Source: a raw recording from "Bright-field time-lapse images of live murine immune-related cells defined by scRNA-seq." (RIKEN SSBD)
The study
The depositors filmed single live mouse cells in bright field, then isolated each with an automated cell picker and profiled it by single-cell RNA sequencing, which gave its type. One set covers three cell lines (T cell, leukemia, hematopoietic progenitor), apparently imaged as a mixture (inferred from the file name); another covers primary blood T and B cells.

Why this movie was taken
It is one recording of many in a collection pairing label-free movies with sequencing-defined cell types, and was not chosen for any event. This cell was assigned to the hematopoietic progenitor line. Single greyscale panel, transmitted light, one focal plane, Nikon Ti2-E, 20x objective. There is no reporter; brightness is optical contrast and depends on focus. 30 frames, 1 min apart, 0 to 29 min. The field is 32 x 32 µm, enlarged 4x (0.08 µm per pixel as shown; original 0.32 µm), with fixed contrast and no frame averaging. The crop appears re-centred on the cell in each frame (inferred), so travel cannot be read. No treatment or stimulus is recorded; medium, temperature and substrate are unknown.

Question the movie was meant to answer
What do the outline, surface and internal texture of this cell look like over about half an hour, and do they change?

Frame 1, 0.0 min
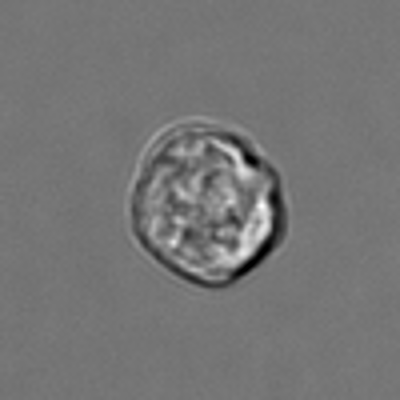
A single mouse hematopoietic progenitor is being filmed, a suspension-type blood cell about 12 to 13 µm across. Cells like this usually have a large nucleus within a fairly thin layer of cytoplasm that holds mitochondria and vesicles. Under the plasma membrane lies an actomyosin cortex, whose tension pulls the cell round; where the cortex weakens or detaches, pressure pushes out a bleb, and where actin polymerises against the membrane, the cell ruffles or protrudes. Because nothing is labelled and no stimulus is recorded, the movie probes only this unprompted behaviour: whether outline, surface and interior change over half an hour.

At the start the cell is intact and roughly round but not relaxed into a sphere. Its edge is faceted, and one flank carries a shallow notch beside a low, broad bulge, so cortical tension is probably uneven there; a small bleb, a ruffle or a membrane fold would all look like this in one frame. The interior is coarsely mottled, as expected from organelles and perhaps chromatin, but no nuclear boundary can be traced with confidence. The continuous edge and textured contents suggest a living cell, without fragmentation or a division furrow. The strong light-dark pair along the notched flank partly reflects focus and refraction.

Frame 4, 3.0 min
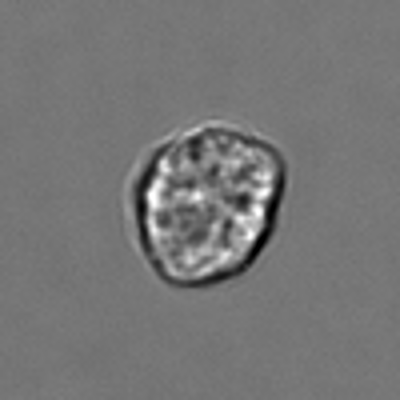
The progenitor keeps remodelling its surface, replacing its bumps and hollows within about a minute while its overall size stays much the same. By 1 min the notch and broad bulge have given way to a small knob on the same flank. By 2 min the opposite end is scalloped into low lobes, and at 3 min these are gone, leaving a smoother, angular, slightly elongated cell. This turnover favours an active cortex over the fixed membrane fold considered earlier. Probably actomyosin tension varies from patch to patch, with small blebs or ruffles rising where it yields and being pulled back in. In other cells blebs expand for roughly 10 to 30 s and are retracted over one to two minutes (PMC4632591), so one-minute sampling would miss much of each cycle.

The internal mottling rearranges over the first two minutes and cannot be followed. From 2 to 3 min, however, part of it carries over in nearly the same orientation, including a bright patch near the centre, while the scallops vanish. The cell therefore probably turned little in that minute, making real smoothing of the surface likelier there than rolling of the scallops out of view; tilt and focus may still contribute. The cell does not pinch, fragment or polarise stably.

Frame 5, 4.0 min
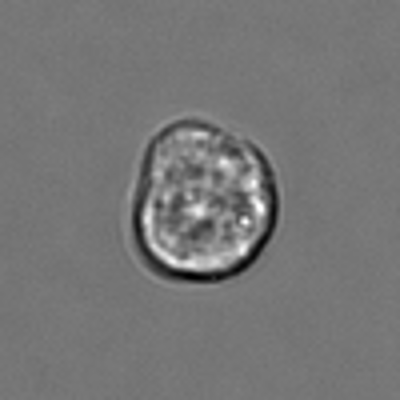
The progenitor now rounds up over most of its surface while one end bulges into a broad, blunt lobe. The corners seen at 3 min have smoothed into an even curve around the main body, and the lobe is set off by a small notch on one side and a faint waist on the other. One reading is that the cortex contracts fairly evenly around the body and yields at this end, so pressure pushes cytoplasm outward. The lobe contains mottled material, though its texture looks finer and fainter than the body's. It is therefore not an obviously clear, organelle-free bleb, and a slower, actin-supported bulge would fit as well. Rolling could also have brought an existing bulge into profile.

Overall size barely changes, which favours reshaping over swelling. A small, bright, ringed spot now stands out near one side of the body, possibly a vesicle or lipid droplet that has come into focus. The waist is too shallow and lopsided to suggest a division furrow.

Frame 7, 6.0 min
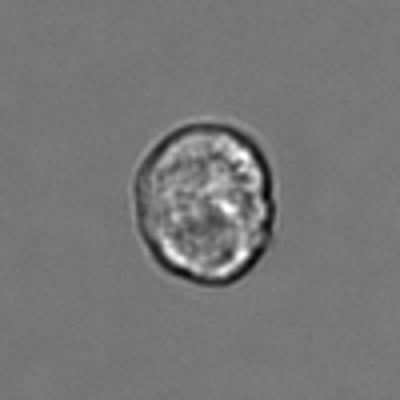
The progenitor smooths away its blunt lobe over two minutes and shifts its surface activity to a neighbouring flank. At 5 min the lobed end is broader and flatter and the cell about half a micrometre shorter along that axis, while the flank carries a low bump beside a shallow hollow. By 6 min the length is back to about 13 µm, but the waist has gone and the bump has shrunk to a few fine scallops on an otherwise smooth oval cell. The lobe, absent at 3 min, was therefore short-lived as a separate feature. Because length was regained, it was probably not simply pulled in: the end drew back briefly, then merged into the oval as cortical tension evened out. Rolling could also have turned the waist out of profile.

Beneath the bump at 5 min, a bright arc runs inside the outline, leaving a thin, paler crescent outside it. By 6 min a similar pale crescent lies along the opposite flank. These may be shallow blebs or cytoplasm at the margin of the body, but refraction at a tilted edge could look the same.

The ringed spot is gone by 5 min, so its identity remains open. Projected area changes by only about 5%, again arguing for reshaping without swelling.

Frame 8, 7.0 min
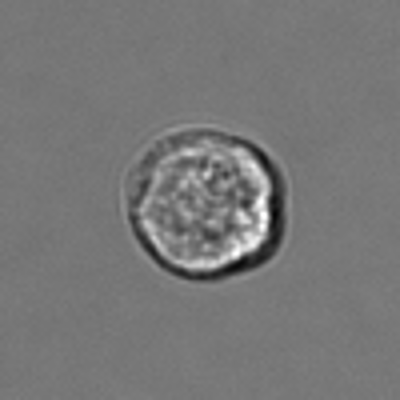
The progenitor rounds up from its oval and gains a broad, shallow skirt of peripheral material around one side. The pale crescent seen along that flank at 6 min now reaches about 2 µm deep and extends around the neighbouring end, with a bright, angular line separating it from the coarsely mottled body. Its growth and faint texture make real cytoplasm likelier than edge refraction alone. It may be a broad bleb, with membrane lifted off the cortex and organelles largely held back. A thin actin-rich lamella, or the nucleus sitting off-centre inside a cytoplasmic rim, would look similar.

On the opposite flank, the fine scallops have given way to a smooth, low bulge, again outside a bright inner line, so surface activity is not confined to one pole. The outline is slightly broader overall, but flattening, rolling or focus could account for that without swelling. The interior mottling has rearranged again, and no division furrow or fragmentation appears.

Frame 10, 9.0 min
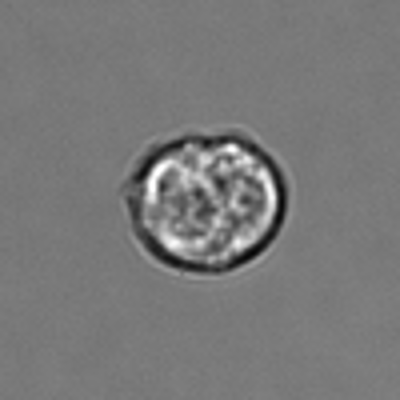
The progenitor takes its peripheral skirt back within a minute and pulls into a compact oval. At 8 min a narrow, nearly even rim replaces both the skirt and the opposite bulge, so the skirt was as short-lived as the earlier lobe. Cortical retraction is the likely cause, though rolling or refocusing could also hide it. The projected outline shrinks modestly by 9 min, consistent with drawing in or tilting and not proof of volume loss.

A shallow dent appears at 8 min and is still there at 9 min, so some surface features outlast a minute. By 9 min a small, faint, pointed tip also projects from one end, near the former skirt; it may be a ruffle, a short actin-supported protrusion or a retraction remnant.

Inside, a pale band crosses the mottling at 8 min and lies obliquely at 9 min, when a bright arc outlines part of one side. A folded nucleus or cytoplasm between organelles could produce this, but so could focus. The one-sided dent does not establish a division furrow.

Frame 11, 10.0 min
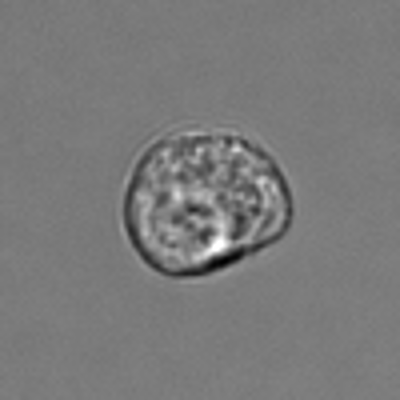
The progenitor spreads out from its compact oval and pushes a blunt lobe from the end opposite the former pointed tip. Both that tip and the shallow dent are gone, so neither lasted more than a minute or two in view. The lobe meets the body at a flattened, slightly hollow flank, where a strong light-dark pair marks a steep or folded surface. Cortical tension probably holds this flank in while the neighbouring end yields.

Curved lines run inside the lobe, roughly parallel to its margin, with smoother material outside them. In other blebbing cells, old cortex can remain briefly beneath newly lifted membrane, which would fit; membrane folds or the nuclear edge would too.

The outline regains the breadth lost by 9 min, favouring reversible reshaping, though its thinner edge suggests a focus change or flattening. Coarse dark patches now sit in one half beside finer granularity, perhaps chromatin beside organelle-rich cytoplasm. The one-sided hollow is not a division furrow.

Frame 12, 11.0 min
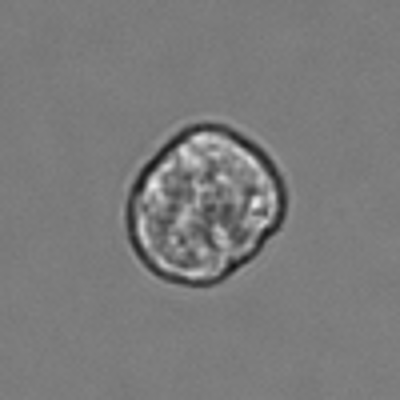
The progenitor draws its blunt lobe back in and rounds up, while the flattened flank beside it partly fills out. That flank now carries a low bulge held between two small notches. If these are the same patches of surface, the cortex that had been holding the flank in has probably yielded in its middle while staying taut or folded at the notches. A small bleb or ruffle would fit, as would rolling that shows the hollow from a new angle.

The curved lines inside the lobe are gone with it, as expected if they were transient cortex or folds, though the thicker dark outline around the whole cell shows that focus has also shifted. The split between coarse patches and finer granularity has disappeared too, which weakens the chromatin-and-organelle reading. A bright spot near the former lobe could be a vesicle or a fold.

The outline stays similar in overall size. A slight kink on the opposite flank does not form a matching cleft, so there is no sign of division.

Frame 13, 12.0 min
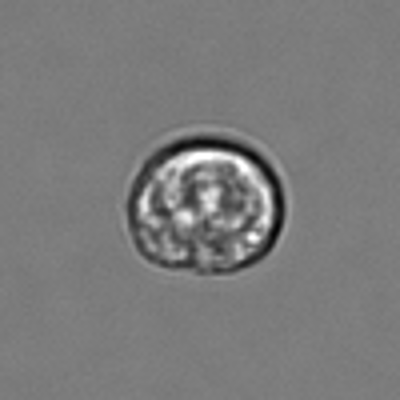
The progenitor pulls in its faceted, notched surface and becomes a compact dome with one flattened side. Both notches and the bulge between them are gone from view, and most of the margin is now a smooth, even curve, as expected if cortical tension has evened out there. The projected outline shrinks by roughly a tenth, mostly along one axis. Contraction into a taller shape or rolling could do this without volume loss, and the darker, thicker edge also suggests a focus shift.

On the flattened side, the dark edge is interrupted at one small spot where faint material reaches slightly outward. This may be a small bleb, a ruffle or a fold seen obliquely; nothing leaks out, so it is not evidence of rupture.

Inside, a dark arch now surrounds a brighter centre, perhaps a folded nucleus or organelles around one, though it could be optical. A bright spot near one flank may be the one seen at 11 min, but its identity is uncertain. No cleft crosses the cell, so division remains unsupported.

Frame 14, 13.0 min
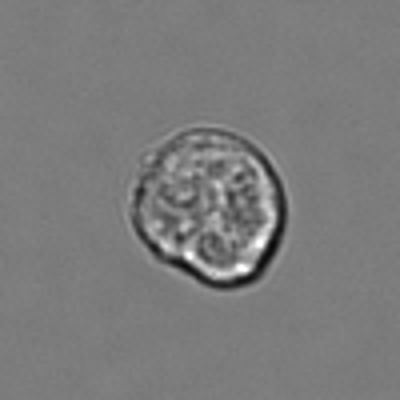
The progenitor loses its compact dome shape and pushes a broad, blunt lobe out from the side that was flattened. If the cell has kept its orientation, the lobe emerges close to the small interruption seen in the edge at 12 min, so that spot may have been an early weak point in the cortex. A shallow dent bounds the lobe on one side only, where the cortex probably still holds or the membrane folds. The mottling reaches close to the lobe's margin, so cytoplasm has moved with the membrane, or rolling has brought an existing bulge into profile.

The outline regains the breadth lost at 12 min, again favouring reversible contraction or tilt over volume loss. The heavy dark edge has moved from the dome to the lobe side, suggesting the cell tilted or rolled. Opposite the lobe, the margin is thin and uneven with a tiny bump, perhaps a small bleb or ruffle.

The dark arch is gone, which weakens its reading as a folded nucleus. A faint ringed body about 3 µm wide near the lobe could be a vacuole, part of the nucleus or an optical pattern.

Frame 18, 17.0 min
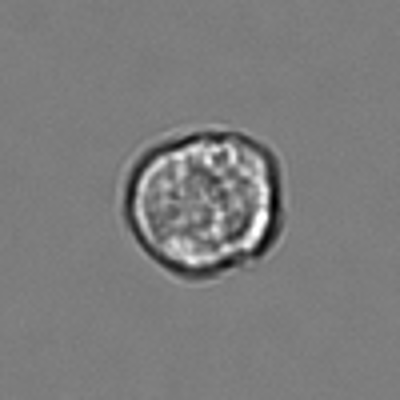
The progenitor withdraws its lobe and then, over the next three minutes, bulges, scallops and tightens again. By 14 min it is a smooth, blunt oval; a bright wedge points inward from one margin, perhaps a membrane fold or nuclear indentation, but it is one-sided and gone a minute later, so it is not a division furrow. At 15 min a broad, finely granular bulge with a thin edge occupies one end. It shrinks into low scallops by 16 min, as expected if cortex re-formed and contracted there. By 17 min the cell is compact, with a small flap overhanging a notch, probably a ruffle, fold or small bleb.

A cluster of bright and dark granules, possibly vesicles, stays beneath the same flank from 15 to 17 min. If it is one cluster, the cell rolled little in the plane of view, making real surface remodelling likelier here, though tilt and focus still contribute. The ringed body is lost by 14 min, weakening the idea of a stable vacuole.

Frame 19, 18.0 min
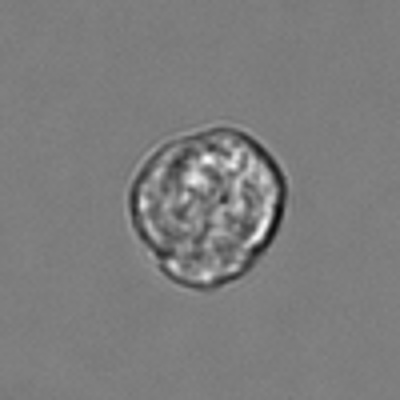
The progenitor pushes a broad, low lobe, about 7 µm across, out from the margin beside the flap seen at 17 min. The cell is now about 1 µm longer along that axis. One shoulder of the lobe is a sharp notch, while the other lies close to the earlier notch. The bright arc along the neighbouring flank also stays in place, and a granule cluster remains roughly where it was on the far side. The cell therefore probably rolled little, making true local bulging the better reading. Cortical tension likely holds at the two shoulders while the stretch between them yields.

Mottled material continues into the lobe without a visible boundary, so cytoplasm has probably flowed in; this does not look like a clear, organelle-free bleb. An actin-supported bulge remains possible. The flap no longer overhangs and has merged into the outline.

The thinner dark edge and sharper interior suggest a focus shift, which may account for some of the altered texture. Although notches now face each other, they cut off only a shallow cap near one end, unlike a mid-cell division furrow.

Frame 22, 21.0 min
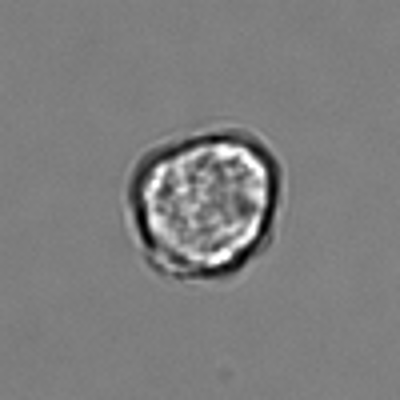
The progenitor absorbs its broad lobe, pushes out thinner material elsewhere, then tightens into a compact, nearly round body. By 19 min the shoulder notches are gone and the cell is drawn out obliquely, with a shallow, faint-edged bulge on a neighbouring flank. That bulge is lost by 20 min, when a crinkled flap about 2 µm deep hangs beside the former lobe, outside a bright inner arc. By 21 min only a small remnant is left there, suggesting progressive retraction.

The flap holds little of the body's coarse mottling. It may be a bleb whose membrane lifted off the cortex and wrinkled as new cortex contracted beneath it, but an actin-supported ruffle fits equally well. Its reduced presence at the same flank over two frames favours real remodelling over rolling.

The outer outline is only slightly smaller than at 18 min, by less than a tenth, although the bright interior looks much reduced inside a thick dark edge. The cell may have contracted or become taller, but the heavy edge and bright inner rim also indicate a focus change, so volume loss cannot be inferred. A tiny bump marks another flank; no furrow forms.

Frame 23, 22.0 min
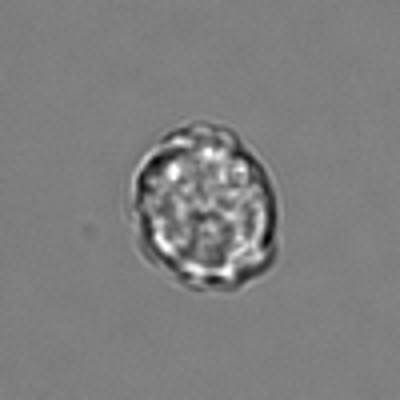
The progenitor breaks out of its compact, rounded state by bulging at two nearly opposite places, lengthening to an oval about 13 by 11 µm. At one end, a smooth margin has become a cap of two or three small scallops, together about 5 µm wide and only 1 to 2 µm high. They probably formed as a cluster of small blebs where cortical tension yielded in neighbouring patches, though a ruffled actin-rich fold would look similar.

Near the other end, a low bulge sits close to the tiny bump seen at 21 min, outside a bright oblique inner line. If the cell kept its orientation, that bump was an early stage of the bulge. The flap remnant beside it has flattened further, as expected if its retraction continued.

The regained length argues against lasting volume loss at 21 min. Bright granules and a small ringed body, possibly vesicles, now appear beneath the scalloped end, but the thinner edge shows focus has shifted. No furrow crosses the cell.

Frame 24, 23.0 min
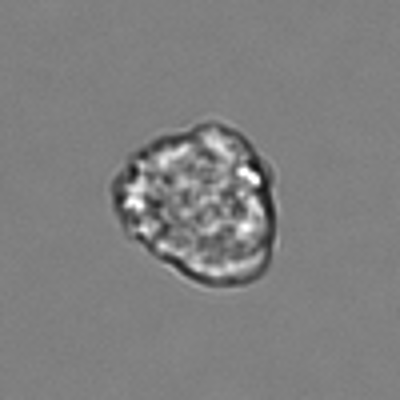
The progenitor widens into a rounded triangle by pushing a broad, blunt lobe out from a flank that was smoothly curved at 22 min. The cell is now about 13 µm across in both directions, having gained 1 to 2 µm along its former short axis. Bright and dark granules reach almost to the lobe's thin, beaded edge, so organelle-bearing cytoplasm has probably flowed in; this is not a clear bleb. The beading could be fine ruffles or cortical folds, but also granules overlapping the margin.

Meanwhile the scalloped cap merges into one low bump, and the bulge near the opposite end smooths into the outline, leaving a pale crescent outside a bright arc. These sites probably regained cortical tension as the new one yielded, though rolling could have exchanged the surfaces in view. The flap remnant is gone, and a slightly hollow flank lies beside the lobe. A bright pair of granules sits near the former ringed body, but its identity remains uncertain.

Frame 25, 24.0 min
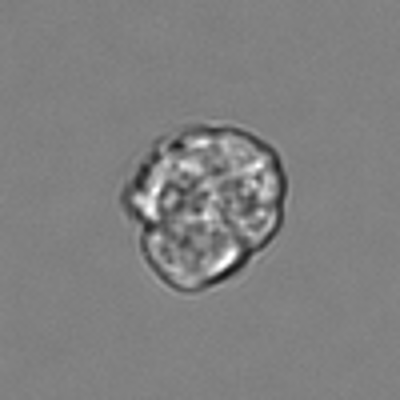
The progenitor pushes a broad lobe, about 9 µm across and 3 to 4 µm deep, out beside the beaded flank, and the slightly hollow margin seen there at 23 min now bulges. A sharp notch bounds each shoulder, as if cortex stays taut or folded at both ends while the stretch between yields. Mottled material fills the lobe, so cytoplasm has probably flowed in, and the unchanged overall breadth of about 13 µm favours redistribution over swelling.

The beaded, granular flank persists next to one notch, shifted slightly around the margin. That suggests at most a modest in-plane turn, and makes fine ruffles or folds somewhat likelier than granules merely overlapping the edge.

A fine line runs inward from the other notch and meets a brighter oblique line, splitting the interior into sectors. These could be membrane folds across the cell's surface or edges of an indented nucleus; sharper focus may have revealed them. The facing notches resemble a furrow, but the neck remains wide and one frame cannot establish division.

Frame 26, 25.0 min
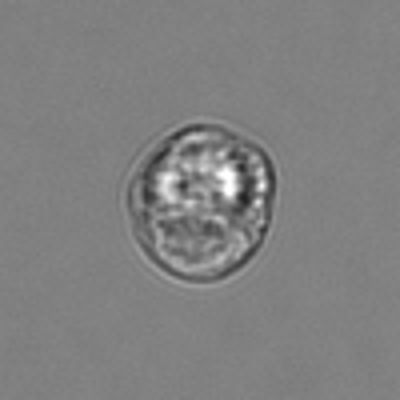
The progenitor smooths its notched, two-part outline into an oval about 12 by 13 µm within a minute, and its projected outline shrinks by about a tenth. Both notches are gone and the wide neck has smoothed over instead of narrowing, which argues against the division furrow considered at 24 min. The lobe's end still forms a broad, even curve, so the cortex probably regained tension around the whole cell, drawing in the protruding parts and blending the lobe into the body. Contraction into a taller shape would lower the projected area without volume loss. Rolling could also have turned the notches out of profile.

The beaded flank has become smooth, with a pale crescent about 1 µm deep outside a dark inner line, perhaps a shallow bleb where the ruffles or folds had been. A row of bright granules, possibly vesicles, now lies beneath the opposite flank.

At the former lobe's end, a scalloped inner line encloses finer material about 6 µm across. This could be a nuclear edge or old cortex beneath lifted membrane. The sector lines have vanished, favouring transient folds, but the two bright patches and altered edge suggest that focus or tilt changed too.

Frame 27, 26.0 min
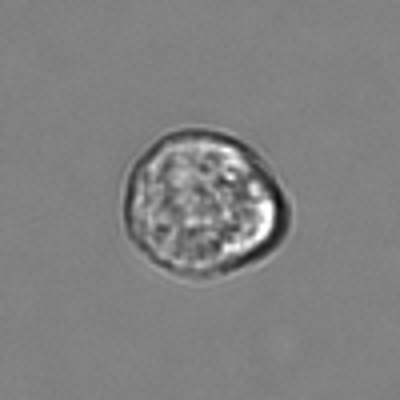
The progenitor switches its long axis within a minute, drawing in the end that carried the former lobe and bulging into a blunt corner on the flank where the row of bright granules lay. It is now about 13 µm across toward that corner and 12 µm at right angles, almost the reverse of 25 min, so the cell is redistributing its contents with little sign of swelling. Cortical tension probably yields at the corner as it tightens across the old lobe, but a quarter-turn of an oval cell could also swap the axes.

The corner's broad dark edge and bright inner arc indicate a steep or tilted surface, so its depth is uncertain. The pale crescent on the opposite flank has largely merged into a firm edge, as expected if a shallow bleb retracted.

The scalloped inner line and both bright patches are gone, replaced by finer mottling. That weakens the nuclear-edge reading, though refocusing could hide a nucleus. No notch or furrow returns, further weakening the case for division.

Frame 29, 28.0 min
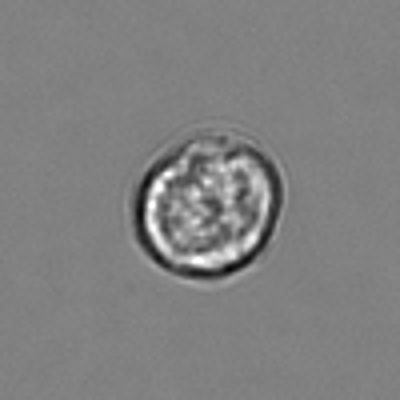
The progenitor draws in its blunt corner, rounds up, then yields at one small patch of an otherwise taut-looking surface. By 27 min the corner has sunk to a faint, low bump and the cell is a nearly even disc about 12 µm across. Its long dimension has lost about 1 µm within that minute, as expected if cortex contracted across the corner, though tilting would also shorten it.

By 28 min the margin is smooth except where a cap about 4 µm wide and 1 to 1.5 µm high rises through a gap in the dark edge. The cap is thin-edged and paler than the mottled body, and a dark, angular line runs beneath it. It is probably a small bleb lifted off the cortex, but a ruffle or fold would fit. The arrangement recalls the interrupted edge at 12 min, which preceded a lobe.

The thicker edge and bright inner rim show that focus or cell height changed, so the altered mottling, and the loss of a small ringed spot seen at 27 min, cannot be read as organelle movement.

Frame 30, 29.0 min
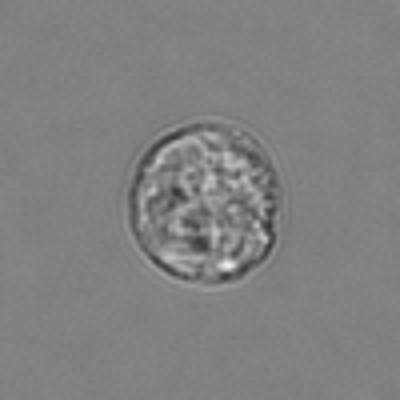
The progenitor ends the movie by expanding at the end that carried the small cap, lengthening from about 11.5 to 13 µm with little change in width, so its projected area grows by more than a tenth. The cap has merged into a broad, smooth curve, and a thin-edged crescent about 1 to 2 µm deep now lies outside a dark inner line on the adjoining shoulder. If the cell kept its orientation, the cap marked a weak cortical patch from which yielding spread, as after the interrupted edge at 12 min. The pointed tip at 9 min did the opposite, giving way to a lobe at the far end, and no other feature of the rim clearly carries over into this last minute, so tilt or rolling remains a strong alternative.

The flank beyond the crescent is beaded and ends at a small notch above a low bulge, probably fine ruffles, folds or small blebs. A bright arc under the opposite shoulder may be a fold or nuclear edge; the finer mottling partly reflects refocusing.

Over 29 min the cell repeatedly reshaped without fragmenting or dividing, and its average projected area was the same, within about 1%, in the first and last ten minutes. That fits an active cortex without stable polarity, but the mechanism and organelle movements remain unresolved.

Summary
A mouse hematopoietic progenitor reshapes its surface throughout the movie, with no recorded stimulus. In such cells an actomyosin cortex pulls the membrane inward against internal pressure. Where it yields, cytoplasm bulges or a bleb lifts, and renewed contraction pulls it back; actin polymerisation can also push out ruffles. The cell starts faceted, with a notch and a low bulge. It forms a blunt lobe at 4 min, a thin peripheral skirt at 7 min, and further lobes at 10, 13, 18, 23 and 24 min. Between them it has more compact outlines, smallest at 9, 12, 21 and 28 min. Most lobes are recognisable for only one or two minutes, and they arise on different flanks. That is about the pace of blebs in other cells, which expand for 10 to 30 s and retract over one to two minutes (PMC4632591). At 24 min facing notches resemble a furrow, but they smooth away by 25 min as the outline shrinks by about a tenth. The cell stays about 11 to 14 µm across, without dividing, fragmenting or polarising stably. Local cortical yielding and recontraction is the likeliest explanation, but no molecule was imaged and rolling may exchange the surface in view.

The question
The movie answers clearly for outline, partly for surface and poorly for interior. The outline changes nearly every minute between compact (9, 12, 21, 28 min) and lobed or angular (4, 18, 23, 24 min). Projected area averages about 118 µm², varies by up to about a tenth around that, and is the same within about 1% in the first and last ten minutes. The surface alternates between smooth stretches and notches, scallops, thin-edged crescents and beading (7, 20, 22, 23, 29 min), but blebs, ruffles and folds cannot be told apart. The interior stays mottled and granular, but its pattern is rarely recognisable a minute later; the clearest exception is 2 to 3 min. In another recording of the same line, the interior pattern usually carried over from minute to minute, so its loss here need not mean fast organelle movement: rolling, tilt and focus probably contribute. The pattern around the rim keeps its orientation fairly well in the first five minutes and from 14 to 21 min, making local reshaping most believable there; after 21 min it mostly does not. One-minute sampling misses fast events, and one cell cannot show what is typical of progenitors.

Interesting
1. Small surface defects sometimes precede lobes. The interrupted edge at 12 min, flap at 17 min, tiny bump at 21 min and cap at 28 min were each followed by a bulge nearby, perhaps because a weak cortical patch spreads. Others were not: the knob at 1 min simply vanished, and the tip at 9 min was followed by a lobe at the opposite end. Confidence is low, since cases are few and orientation is uncertain, especially late on. Fast three-dimensional imaging of membrane and F-actin markers would test it.

2. Protrusions seem to differ in content. The skirt at 7 min, flap at 20 min and cap at 28 min look poor in granules, whereas the lobes at 18 and 23 min are as mottled as the body or more; the lobe at 24 min is mottled but fainter. Membrane detachment and bulk cytoplasmic flow may both occur. Confidence is low to moderate for the appearance, because thin material has less contrast anyway, and low for mechanism. Organelle and cortex labels, with myosin or Arp2/3 inhibition, could separate them.

3. The cell alternates between compact and broader outlines, possibly through whole-cell contraction and relaxation. Compact frames tend to have thick dark edges, suggesting changed focus or height, but the drop at 25 min comes with a thin edge, so focus is not the whole explanation. Confidence is low to moderate. Volumetric imaging with a myosin reporter would separate contraction from tilt. For comparison, one T cell recording also reshaped without a lasting pole, while one leukemia cell kept a long tail; many more cells would be needed to call either a cell-type difference.

